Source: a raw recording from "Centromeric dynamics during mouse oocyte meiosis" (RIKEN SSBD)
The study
The collection holds confocal time-lapses of mouse oocytes in meiosis, on SUMO, PIAS ligases, Sgo2 and PP2A at centromeres, and on centromeric cohesion.

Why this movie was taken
It is one of a set of oocytes expressing tagged SUMO2 or SUMO3, in a conjugatable (gg) or a non-conjugatable (ga) form, presumably so that signal depending on attachment to other proteins can be told from free SUMO. Going by the folder name, this oocyte expresses SUMO2 gg. Green is the tagged SUMO; magenta is not named for this set and is probably H2B-mCherry (chromosomes). It is one of two recordings in the session, probably consecutive parts. There is a single panel: a maximum projection of 10 confocal planes 2.7 µm apart, so depth is lost and overlap in the image need not mean contact. Field 30 µm, 0.085 µm per pixel; 112 frames about 6.62 min apart, 0 to 734.3 min. The meiotic stage at the first frame is not recorded, and no treatment is stated. Whole-field jumps are probably microscope re-centring. Frames are smoothed, gamma 0.8, with fixed contrast for this movie alone; bleaching is uncorrected and one frame is black.

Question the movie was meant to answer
Where is tagged conjugatable SUMO2 relative to the chromosomes, and does its distribution or level change over the recording?

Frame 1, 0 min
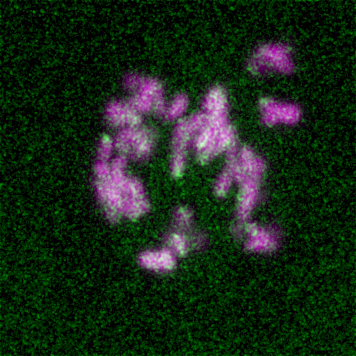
This is a mouse oocyte in meiosis, and its chromosomes have already condensed into separate, rod-like and clumped bodies. In meiosis I, twenty bivalents, each a pair of homologues joined by crossovers and arm cohesion, attach to a spindle that forms without centrosomes, line up, and separate when separase cuts arm cohesin. Centromeric cohesin is spared by Sgo2–PP2A. SUMO2 is a small protein that E1, Ubc9 and ligases such as PIAS attach to lysines through its C-terminal di-glycine, and SENP proteases remove it. The gg form can be conjugated, so this oocyte reports where attached SUMO2 builds up, on top of any free pool.

The chromosomes, probably marked by H2B-mCherry, lie scattered around a chromosome-poor middle with no metaphase plate, which best fits early prometaphase I soon after nuclear envelope breakdown, although the envelope itself is unlabelled. SUMO2 is enriched along the chromatin over a weak, grainy background that is partly noise. It is brighter at a few chromosome tips and in patches within the clusters. Mouse centromeres sit near chromosome ends, so the tips may be pericentromeric regions, but without a centromere marker, and with overlap in the projection, that is a guess.

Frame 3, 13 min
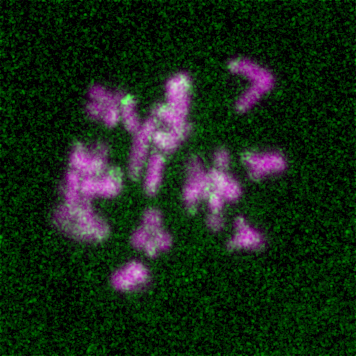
The bivalents are still in prometaphase, shifting and turning individually without yet lining up. They remain spread around the middle, but several crowded clusters have loosened enough to show separate rods. The outlying compact body has become a V within one frame interval. It probably rotated to show its side, as a bivalent joined near one end would, rather than bending or separating. Early, unstable microtubule attachments and pushing along the forming spindle could drive such movements, though neither is labelled.

SUMO2 still coats the chromatin, and its uneven enrichment is clearer. A bright focus sits at the tip of a thin chromosome near the edge of the group; it is present at 7 min and sharper now, so it is not single-frame noise. Fainter caps mark other ends, including the V's tips. This modestly favours pericentromeric SUMO2 conjugates, but chromosome turning could also expose existing sites, so new conjugation cannot be inferred.

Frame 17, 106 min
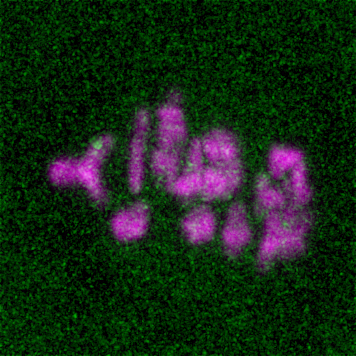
The bivalents are congressing and lining up with one another, so the oocyte has moved deeper into prometaphase I but has no tight metaphase plate. The V-shaped outlier joins the main group between 46 and 60 min, while a compact body that came into view at 20 min approaches more slowly, is still separate at 99 min and is incorporated by 106 min. The group is now a broad, uneven band. Several bivalents have become long, thin rods running roughly parallel across it, as expected if opposing kinetochore pulls stretch homologues along the spindle axis while crossovers and arm cohesion hold them. Rotation could account for part of the lengthening, and biorientation remains unproven without labelled microtubules.

SUMO2 leaves the chromatin early: its excess over the nearby cytoplasm falls by about 60% by 53 min, while the cytoplasmic signal rises by about a third and the chromosome label stays steady. Bleaching alone would not brighten the cytoplasm, so release from chromatin, probably by deSUMOylation with less new conjugation, fits better, although a change in depth could contribute. The tip focus stays bright until about 33 min and fades by about 60 min. A few faint spots remain, one of them on the side cluster at 93-106 min.

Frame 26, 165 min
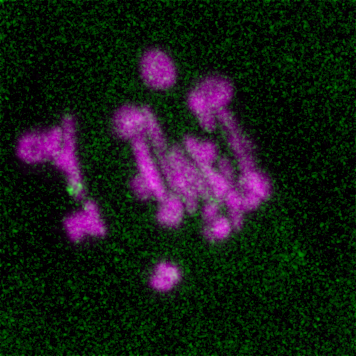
The bivalents are still in prometaphase I, and their alignment is being reworked rather than tightened. The band breaks into loose rows by 119-132 min. By 146 min, long, thin chromatin rods slant across the group, while compact bodies lie outside at either end and remain apart at 165 min. Earlier congression was therefore not stable. In mouse oocytes, kinetochore attachments are repeatedly corrected before biorientation, which could explain this, with the rods held under tension. Spindle rotation or overlapping bivalents could also contribute, and no coordinated homologue separation is visible.

One SUMO2 focus stands out on the peripheral chromatin. It is clear by 112 min on the side cluster, similarly bright at 126-146 min, by then at the tip of a tapered chromosome, dimmer at 152 min and bright again at 165 min. Its persistence argues against general loss of focal SUMO2, though its link to the early tip focus is uncertain. No comparable spots mark most chromosome ends, which weakens the pericentromeric reading; a locus-specific conjugate or attached SUMO-rich aggregate is possible. Elsewhere, SUMO2 remains a faint chromatin coat.

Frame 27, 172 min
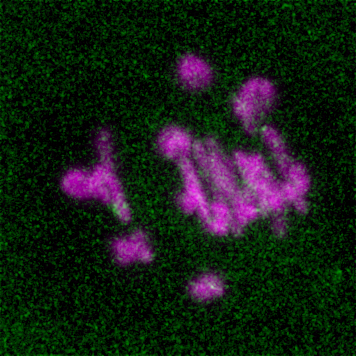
The bivalents remain in prometaphase I, adjusting their positions without congressing further. After discounting the whole-field shift, one side of the array has slipped relative to the other roughly along the rods while their slant hardly changes. This suggests bivalents sliding individually along a probable spindle axis rather than simple in-plane rotation, although tilt in depth could contribute. The rod nearest the side cluster has shortened slightly, consistent with fluctuating kinetochore tension or tilt. The compact bodies beyond the ends of the rods remain unincorporated, so some bivalents probably still lack stable bipolar attachment, and homologues show no coordinated separation.

The SUMO2 focus dims but stays near the same tapered tip, appearing in both frames as weak patches on either side of the chromatin. Its position supports attachment to that chromosome. Paired sites or a surrounding patch would explain this shape, but do not establish a centromere. The dimming could reflect deSUMOylation, but one interval cannot exclude a change in depth or orientation.

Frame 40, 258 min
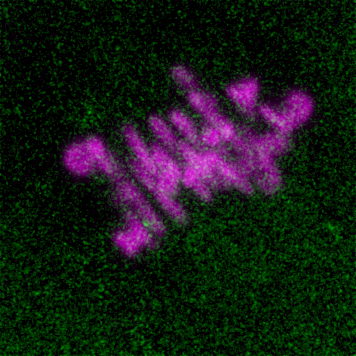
The bivalents have resumed congression and now form one broad, staggered array, so the oocyte is in late prometaphase I, approaching metaphase. The outlier on one flank stretches into a rod at 185 min and is incorporated by 198 min. On the opposite flank, two bodies lie side by side at 185 min and enter separately. One reaches the array's edge by 212 min, while the other elongates toward it and joins by about 232 min. The side cluster closes its gap over the same period. Elongation along the shared rod axis suggests that the outliers gained pulling attachments, probably followed by biorientation. Rods still project unevenly and compact bodies remain at the margins, so alignment is incomplete; no coordinated homologue separation is visible.

SUMO2 remains a faint chromatin coat. Its focus near the side rod's tip recovers by 185-192 min, dims at 198-205 min and is clear again from 212 min, so the 172-min dimming was not lasting deSUMOylation; depth or orientation is likelier. A bivalent on the far flank carries a comparable focus at 205 min, but only briefly. Off the chromatin, a faint SUMO2 patch keeps its place about 10-14 µm from the array's centre, and by 251-258 min a second lies on roughly the opposite side. They might mark spindle-pole material.

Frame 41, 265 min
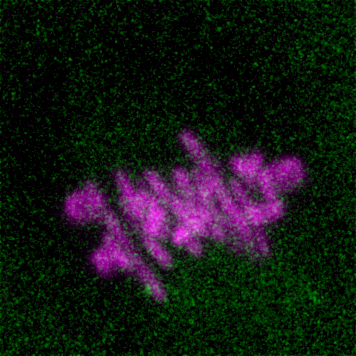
The bivalents continue congressing in late prometaphase I, with stragglers at both edges of the array moving inward. After allowing for the whole-field shift and a slight turn, the compact body that lay beside the side rod's tip has moved about 3-4 µm toward the array's midline, roughly along the rod axis. The rod's far end is now exposed. On the opposite edge, the small wedge-shaped body has also moved closer to the group. These inward steps fit microtubule-driven sliding, probably by kinetochore pulling or chromosome-arm motors, though tilt in depth could exaggerate them. The other rods keep their slant and staggered ends, with no coordinated homologue separation.

The move helps place the SUMO2 focus: it stays on the side of the rod near its tip while the neighbouring body leaves, so it most likely belongs to the rod. It looks dimmer and broader, but its earlier recovery warns against reading this as deSUMOylation. Elsewhere, SUMO2 remains a faint chromatin coat.

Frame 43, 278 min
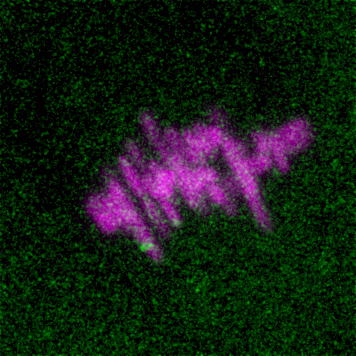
The bivalents are still congressing in late prometaphase I, and the array is becoming narrower along the rod axis. The two compact bodies flanking the SUMO2-marked rod draw together by 271 min and form one cluster beside it by 278 min. The array is about a tenth thinner along the rods than at 265 min, as sliding toward a shared spindle equator would produce, while the rods keep nearly the same slant. On the opposite flank, one bivalent stands out as a straight rod about 9 µm long, probably under bipolar tension, though some of its clarity comes from neighbours moving away. Compact bodies still lie beyond it, and no coordinated homologue separation is visible.

The SUMO2 focus brightens by 271 min and stays distinct at 278 min, so its dimness at 265 min was not lasting loss. Chromatin now extends roughly 1.5 µm past it, making it subterminal rather than a tip cap. This weakens a strictly terminal centromere reading but leaves pericentromeric chromatin possible. A neighbouring rod's tip carries a smaller SUMO2 spot, so far seen clearly only at 278 min.

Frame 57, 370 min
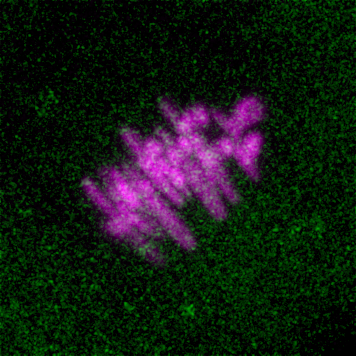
The bivalents spend this interval loosening and then re-forming a broad array, so the oocyte is still in late prometaphase I without a stable metaphase plate. The wedge-shaped body swings out on the far flank by 311 min. Rounded bodies then bulge from several margins at 324-337 min, before most draw back in by 357-370 min. The rods now lie nearly parallel and across the array's long axis, as expected for bivalents stretched between opposing poles. The temporary loosening is consistent with continuing attachment correction, though spindle rotation could expose overlapped bivalents. No coordinated homologue separation is visible.

The SUMO2 focus near the side rod's tip is clear through 304 min, indistinct at 311 min, visible again at 331 and 357 min and faint now. This again favours a lasting site seen at changing depth or angle. Faint SUMO2 patches recur through the interval about 10-14 µm from the array's centre: one on one side, and two about 12 µm apart on the other. At 370 min the pair straddles the rod axis, with the single patch roughly opposite. They probably mark spindle-pole material, perhaps with one pole split or broad, although without a pole marker aggregates remain possible. Bright off-chromatin specks at 291 and 311 min do not persist.

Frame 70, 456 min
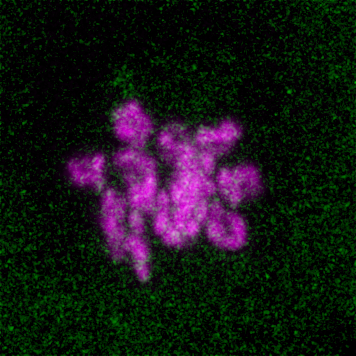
The spindle is probably turning and starting to tip out of the imaging plane, and the bivalents lose their parallel order, so the oocyte is still in prometaphase I. Between about 370 and 456 min the rods swing roughly 30° toward a new common axis. Compact bodies protrude from the array, and by 456 min it has broken into clumps, a few remaining rods and a ring about 3 µm across, first clear at 443 min. The ring is probably a bivalent held by crossovers near both ends, viewed side-on and weakly stretched. Tilting of the spindle in depth would shorten many rods at once; loss of bipolar tension could also contribute. The homologues do not move apart as two sets, so this is not anaphase I.

Two SUMO2 patches on opposite sides of the array turn with the rods by about 30-40° and stay visible until 450 min, when only one remains clear. They draw together from about 25 µm apart at 370 min to about 19 µm at 450 min. Turning together around the array strongly favours spindle-pole material over free aggregates, and their approach fits a tilting spindle, although real shortening is possible. A SUMO2 focus lies near a side rod's tip at 397-404 and again at 417-423 min, but cannot be followed securely; chromatin otherwise keeps a faint SUMO2 coat.

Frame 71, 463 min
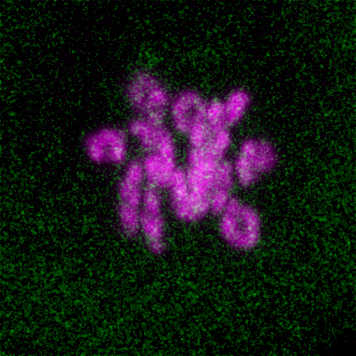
The bivalents are still in prometaphase I, and some at the margins move or turn individually while the rest of the array largely holds its shape. After allowing for the whole-field shift, the ring bivalent has moved about 2 µm farther out, roughly parallel to the remaining rods. It stays closed with a clearer central hole, so its homologues have probably not come apart, and the move looks like sliding toward one pole with unbalanced or lost attachments. A second ring opens at the opposite margin and a flank body becomes a horseshoe, probably as bivalents rotate to show their sides. The two neighbouring rods keep their length and direction, so this interval gives little support for further tilting of the whole spindle.

SUMO2 remains a faint chromatin coat, without a reliable focus on either ring. The off-chromatin patch stays within about 1 µm of its place beside the array, consistent with spindle-pole material, though one interval adds little.

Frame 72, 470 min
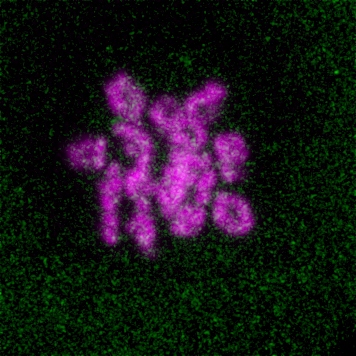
The bivalents are still in prometaphase I, and they keep turning and shifting individually instead of congressing. After allowing for the whole-field shift, the closed ring bivalent has reversed its previous outward slide, moving about 1-1.5 µm back along the rod axis. Its neighbour on the same flank moves the same way by less, while the two rods barely turn, so a local shift fits better than in-plane rotation of the whole spindle. Such back-and-forth movement would be expected if kinetochores bind and release microtubules from opposite poles, though uneven tilt could contribute.

Several bivalents now show their sides: one marginal clump opens into an oval loop, compact bodies at another margin become a curved arm, and a rounded body separates from the central mass. The second ring now looks like a horseshoe, but its faint far side suggests tilt more than crossover loss.

SUMO2 remains a faint chromatin coat. The off-chromatin patch is no longer distinct at its expected place; only a weak one lies about 5 µm away beside the same margin. If this is pole material, spreading or tilting could account for the change, but one faint frame cannot decide.

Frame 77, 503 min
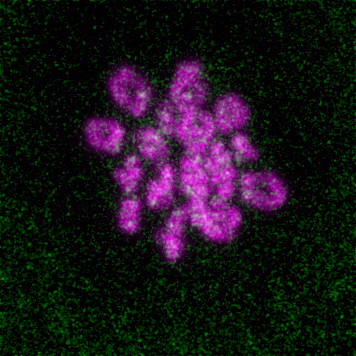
The bivalents are still in prometaphase I, spread into a rosette and turning so that more of them show their sides, most likely because the spindle axis is tipping toward the viewing direction. The array's outline has grown by about a tenth since 476 min without splitting into two sets. Until 496 min the bivalents keep turning individually, and the ring on one flank stays closed while stretching outward. By 503 min the long side rod, beaded for several frames, looks like two bodies with a narrow gap and little change in overall length. The curved bivalent beside it looks like two pieces along the same axis, and the central mass opens into separate bodies. Release of arm cohesin could open such gaps, but several rings remain closed and nothing moves poleward, so tilt and loosened overlaps explain them better.

SUMO2 remains a faint chromatin coat. A weak haze lies at one margin, about 6-7 µm from the array's centre at 476-490 min and among the marginal bivalents at 496 min, closer in than the earlier patch. Pole material tipping over the array would look like this, though a diffuse pool around the chromosomes is also possible. The haze is indistinct at 503 min, and no new enrichment marks the apparently parted bodies.

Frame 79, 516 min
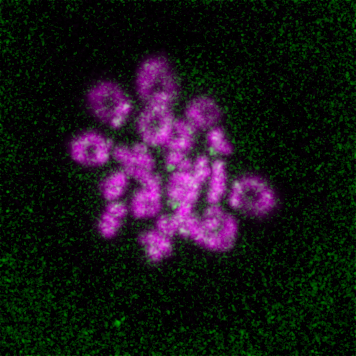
The bivalents remain in prometaphase I, with no progress toward homologue separation. The two bodies from the long side rod stay close, their centres moving from about 3.5 to 3 µm apart, and the two pieces beside them have come together into one curved body. Homologues released from arm cohesin should keep moving poleward. Several rings also remain closed, as crossovers held by arm cohesion would require. On the other side of the central mass, a thin rod comes clear of its neighbour, more likely by sliding out of overlap than by a split. The rosette, with rings around its rim, fits a spindle seen nearly end-on, although weak tension on the outer rings is likely too.

SUMO2 forms three small foci at 516 min: one in a gap within the array, one at a small bivalent's end and one beside the central mass. They follow a weak haze between chromosomes at 509 min. The haze could be free SUMO2 in the spindle region, since non-conjugatable SUMO2 gives a similar haze around the chromosomes in another oocyte. The foci could be local conjugates or SUMO-rich assemblies, but they need to persist. A separate speck about 6 µm from the chromosomes lasts across both frames and is probably a cytoplasmic aggregate.

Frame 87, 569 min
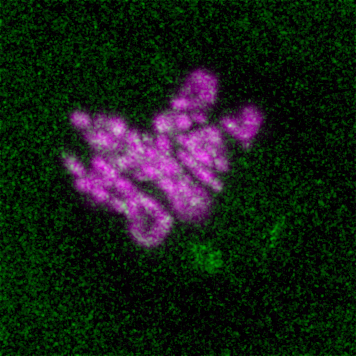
The spindle axis swings back into view and the bivalents close up along a common axis, so the oocyte approaches metaphase I. Between 523 and 536 min the rods' projected direction turns by about 60° while several marginal rings barely move. An in-plane turn of the whole spindle would carry the rings round; a spindle viewed nearly end-on needs only a small change of tilt to give this effect, although local realignment remains possible. From 549 min the array also turns and closes up. By 569 min the rods lie nearly parallel across a broad plate, as bipolar tension would produce, with stragglers on one flank. At least one ring stays closed, and no homologue sets separate.

The three SUMO2 foci do not persist. A compact SUMO2 patch appears over one margin at 536-542 min, about 6 µm from the array's centre. It moves out past the rods' ends to about 10 µm by 569 min, turning the same way as the rods, when a fainter streak lies beside it. A spindle pole tipping into the imaging plane would move like this. The cytoplasmic speck, last seen at 542 min, did not follow the rods, favouring an aggregate. Cytoplasmic SUMO2 begins to brighten, roughly doubling by 569 min. Several thin rod tips look relatively SUMO2-rich, modestly reviving the pericentromeric reading.

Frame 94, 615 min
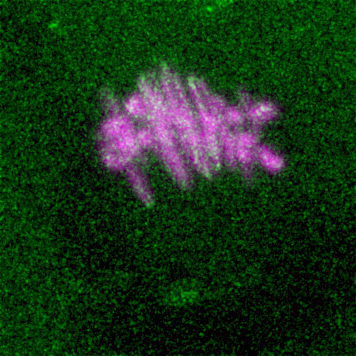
The bivalents line up under shared bipolar tension, bringing the oocyte close to metaphase I. Through 582 min the array closes up; by 595-609 min the marginal rings draw into its flanks and the central bivalents become thin, parallel rods, some spanning about 10 µm, though overlap may exaggerate this. The plate lies across the rods, but at 615 min a rod still projects on one flank and compact bodies remain at both. No homologue sets separate, so crossovers and arm cohesion probably still resist the pull.

The SUMO2 patch beyond the rods turns about 25° with them and moves from roughly 10 to 14 µm from the array's centre. Fainter patches appear on the opposite side from 582-595 min. This favours spindle-pole material on a less tilted, perhaps lengthening, spindle. SUMO2 is also enriched at several pole-facing rod tips, up to about twofold relative to the chromosome label in the middle of the array. Bioriented centromeres should lie there, so this strengthens the pericentromeric reading doubted at 165 min, although sparse chromatin at the tips adds uncertainty. Cytoplasmic SUMO2 more than doubles and the chromatin excess rises by about a third, probably through continued synthesis, with a depth change possible.

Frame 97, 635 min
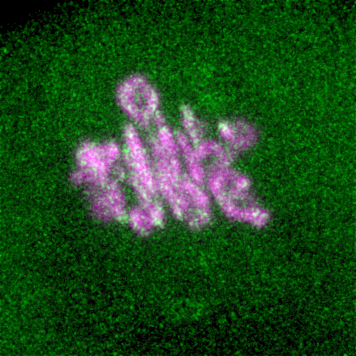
The near-metaphase alignment does not hold: the bivalents slip out of register, so the oocyte is back in late prometaphase I. At the array's margin next to the flank cluster, a compact body bulges out by 622 min, moves about 4 µm poleward along the rod axis and opens by 635 min into a closed ring roughly 3.5-4 µm across. Its intact loop argues against anaphase I. Unbalanced kinetochore pulling probably displaced it, with rotation exposing its hole. The projecting flank rod draws in, and the central rods keep their slant but look shorter.

The SUMO2 patches beyond opposite sides of the array dim and draw together, from roughly 24 to 22 µm apart by 628 min and perhaps 18 µm by 635 min, although the last is faint. If they mark poles, the spindle is shortening or tilting in depth, either of which could relax or foreshorten bivalents. SUMO2 remains relatively enriched at several rod tips, but is patchy around the ring without clear paired foci, so the pericentromeric reading gains little.

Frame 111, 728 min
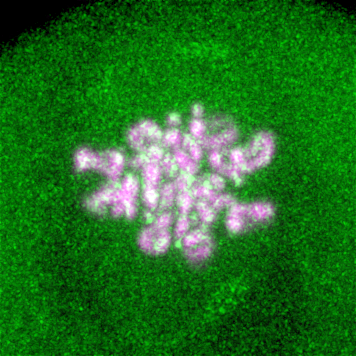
The bivalents align once more and then lose alignment, so the oocyte probably still has not entered anaphase I. The displaced ring draws back into the array by 668 min, and through 695 min long rods again run side by side under probable bipolar tension. By 714 min, compact bodies bulge from the margins; by 728 min, most rods have shortened and the bivalents form a loose rosette. Closed rings and the lack of two polar sets argue against homologue separation. Unstable attachments could keep the spindle checkpoint active, consistent with such a long prometaphase. The oocyte's edge has come into view beyond one side, roughly 8-13 µm from the nearest chromosomes, so that end of the spindle may lie close to the cortex.

The SUMO2 patches beyond the array stay about 20-22 µm apart from 695 min. If they mark poles, lost tension explains the shortening better than whole-spindle tilt. On the side facing the cortex, a second patch persists about 11-12 µm from the first through much of the interval, so this pole could be broad or split, which would destabilise attachments. SUMO2 foci become several between and beside chromosomes by 714-728 min, too irregular to identify as paired centromeres. Cytoplasmic and chromatin SUMO2 also brighten despite possible bleaching. Non-conjugatable SUMO2 brightens in the cytoplasm of another oocyte too, so this rise probably reflects synthesis or depth rather than conjugation.

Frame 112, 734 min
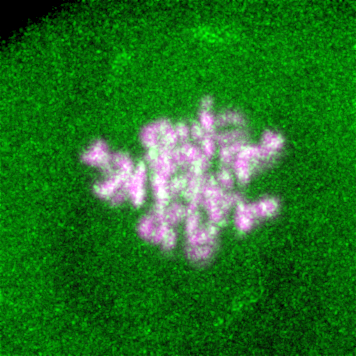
The bivalents remain in prometaphase I, but the rosette starts to tighten as some regain stretch along the rod axis. After allowing for the field shift, a small body at one margin moves about 1.5 µm inward, while two central rods look longer and more continuous. Several loops turn compact or lose their clear holes, most likely by rotating edge-on, since no partners move apart toward the poles. The SUMO2 patches beyond the array separate from about 21 to 23 µm; if they mark poles, a slightly lengthening or less tilted spindle could be restoring tension. The recording therefore ends without visible anaphase I, probably because attachments stay unstable, though imaging or tagged SUMO2 expression might contribute.

SUMO2 concentrates in one focus beside a central rod, where a weaker patch already lay at 728 min, while the spot beside a lower ring is gone. Across the movie, SUMO2 coats chromatin persistently but its foci are mostly transient, and a consistent pericentromeric location remains unproven.

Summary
In meiosis I, microtubules pull homologues toward opposite poles while crossovers and arm cohesin hold them together. The resulting tension stretches bivalents and stabilises attachments until separase cuts arm cohesin. This oocyte's bivalents start scattered, probably in early prometaphase I (0 min), and form an uneven band by 106 min. They loosen, then gather into a staggered array of probably stretched rods by 258 min. Around 384-530 min the rods give way to a rosette with closed rings. Opposite SUMO2 patches draw in as it begins, and one moves out again from 542 min, so the spindle probably tipped nearly end-on; some tension may also have been lost. Gaps seen at 503 min do not progress. The bivalents form a near-metaphase plate at 595-615 min, slip at 635 min, recover through 695 min and loosen again by 728 min, this time with the patches still about 20 µm apart. No two polar sets form by 734 min. Repeated slipping fits unstable attachments keeping the spindle checkpoint active, though microtubules and checkpoint proteins are unlabelled.

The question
Tagged SUMO2 overlaps chromatin throughout, as an uneven coat with mostly transient foci. The coat's excess over cytoplasm falls by about 60% within 53 min while the cytoplasm brightens, so SUMO2 probably leaves chromatin rather than only bleaching. A SUMO2 ga oocyte starts with almost no chromatin excess and lacks bright foci, which supports conjugation as the source of both, although only one ga SUMO2 oocyte was compared. From about 550 min cytoplasmic SUMO2 rises roughly tenfold and the chromatin excess about doubles. The ga oocyte's cytoplasm also brightens, so synthesis or depth is likelier than new conjugation alone. Rod ends look SUMO2-enriched at 602-622 min. Both array edges are enriched in another gg oocyte near metaphase, and compact foci mark its chromosomes after anaphase I. This favours pericentromeric SUMO2; another study describes SUMO-2/3 as concentrated at centromeres (PMC4616058). Without a centromere marker it is unproven.

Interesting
1. SUMO2 patches probably mark spindle-pole material. Two opposite patches turn with the rods by 30-40° at 370-450 min, and one moves outward with them at 542-615 min. Confidence is fairly high that they follow the spindle, low that they need conjugation, because a ga oocyte shows a faint signal beyond its chromosomes. Co-imaging pericentrin and microtubules would test this.

2. The oocyte gains and loses alignment for 12 hours without anaphase I. Another gg oocyte separated its homologues at about 609 min, while the SUMO2 ga oocyte had not by 734 min, so conjugatable SUMO2 is not an obvious cause. Two patches on one side, 11-12 µm apart at 298-400 min and again late, raise the possibility of a split pole. Confidence in the cause is low. Uninjected controls, pole markers, Mad2 and Mps1 inhibition would help.

3. One bivalent seems to keep a subterminal SUMO2 focus from about 112 to 304 min, and again at 331 and 357 min, with few lasting equals. It could be a locus-specific conjugate or an attached aggregate. Confidence is moderate that it stays on that bivalent, low about its identity. Centromere and rDNA labels, plus Ubc9 inhibition, would help distinguish these.

